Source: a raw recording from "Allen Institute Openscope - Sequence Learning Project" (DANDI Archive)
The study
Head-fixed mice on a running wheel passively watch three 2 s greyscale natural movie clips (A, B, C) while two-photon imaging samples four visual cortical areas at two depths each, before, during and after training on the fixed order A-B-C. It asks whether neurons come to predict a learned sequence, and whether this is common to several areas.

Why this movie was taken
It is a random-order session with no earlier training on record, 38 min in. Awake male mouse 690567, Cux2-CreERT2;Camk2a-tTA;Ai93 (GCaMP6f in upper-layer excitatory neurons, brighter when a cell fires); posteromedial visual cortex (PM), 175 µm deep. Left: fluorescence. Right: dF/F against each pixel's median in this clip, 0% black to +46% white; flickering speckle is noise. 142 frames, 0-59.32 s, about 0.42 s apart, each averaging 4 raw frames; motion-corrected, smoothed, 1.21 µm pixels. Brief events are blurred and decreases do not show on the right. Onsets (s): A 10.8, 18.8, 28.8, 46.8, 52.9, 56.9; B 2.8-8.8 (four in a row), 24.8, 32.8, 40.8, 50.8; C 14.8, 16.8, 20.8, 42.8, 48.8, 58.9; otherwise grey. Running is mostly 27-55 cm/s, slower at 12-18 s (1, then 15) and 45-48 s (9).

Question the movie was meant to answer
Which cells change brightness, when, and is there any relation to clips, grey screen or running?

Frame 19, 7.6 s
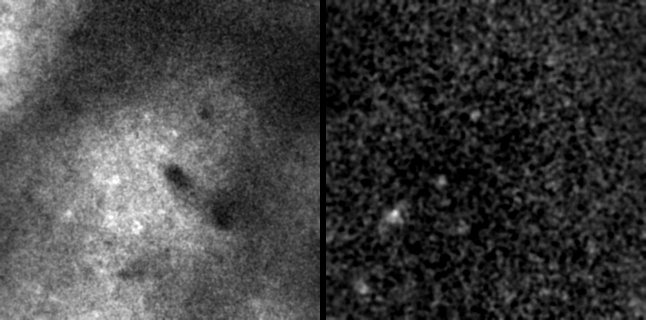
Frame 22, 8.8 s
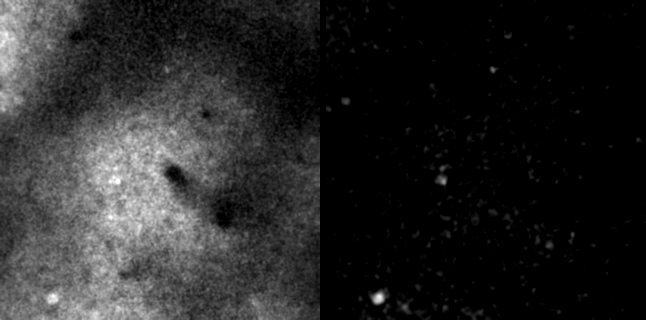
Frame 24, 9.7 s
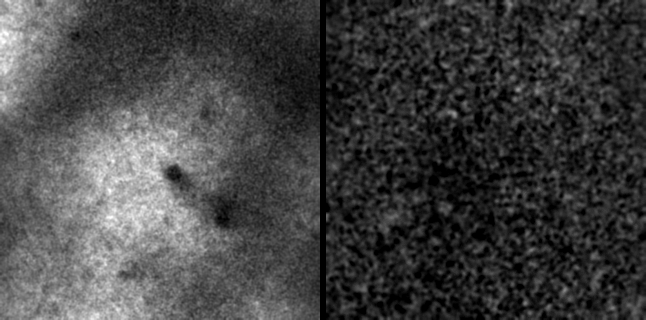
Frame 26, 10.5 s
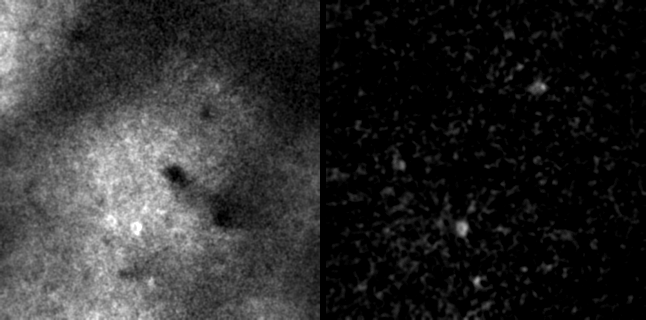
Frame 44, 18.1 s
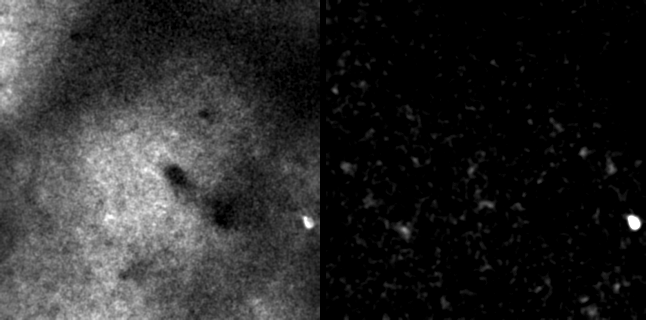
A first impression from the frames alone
A second lower-left neuron recurs in mid B, beside the late-B neuron. Seen: a site next to the late-B lower-left soma brightens at 7.6 s (0.8 s into B3), 10.1 s (1.3 s into B4) and 33.7 s (0.9 s into B6), with a faint spot at 25.7 s (0.9 s into B5). The known neighbour peaks near clip end (4.6, 6.7, 8.8, 26.9 s). The notes logged the mid-B spots one at a time as 'beside' the late-B cell and never linked them. Inference: two adjacent neurons divide one clip in time, as expected if local neurons have different feature or receptive-field tuning, so B can be read out in phases within a few tens of micrometres.

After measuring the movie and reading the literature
Two adjacent neurons fire at different clip moments
In a mouse's higher visual cortex, one neuron brightened about one second into the same two-second film clip in 8 of 8 showings, and clearly in 6 of 9 showings five days later, while a neighbour about 22 micrometres away brightened around the clip's end on the first day but at the start of another clip on the later day.

What is not supported comes first. The test of lasting phase division came out against it: five days later the same two sites no longer share clip B (0 of 1 repeat). The cause of the tuning cannot be tested here, because receptive-field, eye and stimulus-content data are absent. The suggested test over all B trials of the session cannot be run: the movie holds eight.

The observation itself is real. Two soma-sized spots lie about 22 um apart. With local background subtracted and the neighbour excluded from the ring, M peaks 0.5-1.5 s into clip B and L at 1.8-2.6 s, M first in 8 of 8 trials. M's 8 B trials all exceed all 21 A, C and grey trials, including four not cited as mid-B by the first reader, though two trials are weak. None of 400 random discs did as well.

Processing could have misled. The whole field brightens in mid B by similar raw amounts in dark and bright tissue, the mark of screen light reaching the detector. It explains the noisy mid-B frames, not M, which is local and flat in 3 of 3 equally bright non-B frames. Four-frame averaging blurs timing by 0.42 s: it cannot create the roughly one-second M-L separation, but it leaves L's start relative to clip end uncertain. Using the light leak as a clock, stamps lie near frame centres, so in two trials L starts before clip end; in two others it peaks inside the following A. Median-based dF/F could not produce the result, since the left panel was measured. A one-minute excerpt limits every count.

In rec_16015502, the same field five days later, M responds to B again, with the mouse motionless: 6 of 9 B trials exceed all 19 A/C trials; three do not. L instead brightens at the start of A in 8 of 10 trials. Training, drift, behavioural state and depth cannot be separated.

Differently timed neighbours are ordinary. Fifteen of 77 active sites prefer one clip, and same-clip pairs differ in time window exactly as chance predicts (24 of 31, shuffled mean 24.2). LM shows two such pairs near 20 um; three other movies show none. The record has no cell-level results and no dataset paper was found. The nearest opened paper, PMC10619982, already reports movie-segment tuning in nearly all V1 and AM-PM neurons. What remains new is one well-measured pair and one cell's repeat after five days.

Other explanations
1. Screen-light leak or display scaling makes the mid-B spots: under 3%. The field-wide rise is real, but M is soma-sized, survives ring subtraction, is matched by 0/400 discs, and is flat in 3/3 equally bright non-B frames.
2. One cell, neuropil or motion crosstalk: about 2%. Separate fixed positions, r=-0.09.
3. M responds to the brightness rise in mid B rather than to specific features: about 20%, open. M peaks near the brightest part of B; only three equally bright non-B frames argue against it.
4. Running drives M: under 3%. M repeats with running at 0 (record).
5. L is an offset/transition cell: about 25%. For: activity mostly straddles 2.0 s; at 1.6-2.25 s it is 13.8-37.3% in 5/5 trials followed by B or grey against 3.9-9.3% in 3/3 followed by A or C (1/56 by chance, post hoc), and at most 6.8% in 9/9 B-to-C transitions on day 5. Against: with centred stamps the B5 and B6 response starts before clip end, and the trials already differ at 1.7 s, before the next stimulus can matter, so trial-to-trial gain is an equal account.
6. L's change by day 5 is drift, training, immobility, or a different depth (175 vs 167 um) or cell: cannot be separated with one minute per day.

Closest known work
Nearest opened: PMC10619982: about 97% of V1 and AM-PM neurons in awake mice have 'movie-fields', elevated firing in particular segments of a natural movie. Same: cells of higher visual areas including PM with fixed times in a movie. Differs: Neuropixels, one 30 s movie, and no local pair comparison in the passages read. Left as new: only this imaged pair at 22 um, and M's repeat 5 days later. It cites Yen et al. 2007, 'Heterogeneity in the responses of adjacent neurons to natural stimuli in cat striate cortex', and Kampa et al. 2011 on local layer 2/3 populations; by title closer still, but neither was opened.
PMC8397750 (opened): mouse V1 cells respond to a movie in sparse episodes, stable in time but varying in gain over weeks. Like M; differs in area.
PMC8397766 (opened): V1 movie response events appear, disappear and change size across sessions. Like L's change; differs in area.
PMC4974656 (opened): mouse V1 tuning is diverse with weak clustering (about 40 um); gratings, not movies.
PMC13585280 (opened): natural-scene preference across areas including PM; no local time division in the passages read.

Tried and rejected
Light leak or neuropil as the source of M: rejected. One soma with two phases: rejected. Chance picking from many sites: time-shift null gave mean 0.07 sites (max 1) at AUC >=0.95 against 15 of 77 seen. Running: rejected. Neighbours or same-clip cells dividing a clip more than chance: not found (24 vs 24.2). L late-B coding stable across days: not found. My first reading, that all of L's activity overlaps or follows clip end, depended on stamps marking frame starts; a check argues against that and it is withdrawn.
Uninformative: time-shift null in rec_16015502 (5 seen, 6.3 null, because order is fixed); leak clock in that movie (flat). V1 rec_16015444 gave 1 tuned site of 171. In rec_16015502 M also tests positive at 1.6-2.7 s (p=0.0036), but because C trials are negative there, not because B is high.

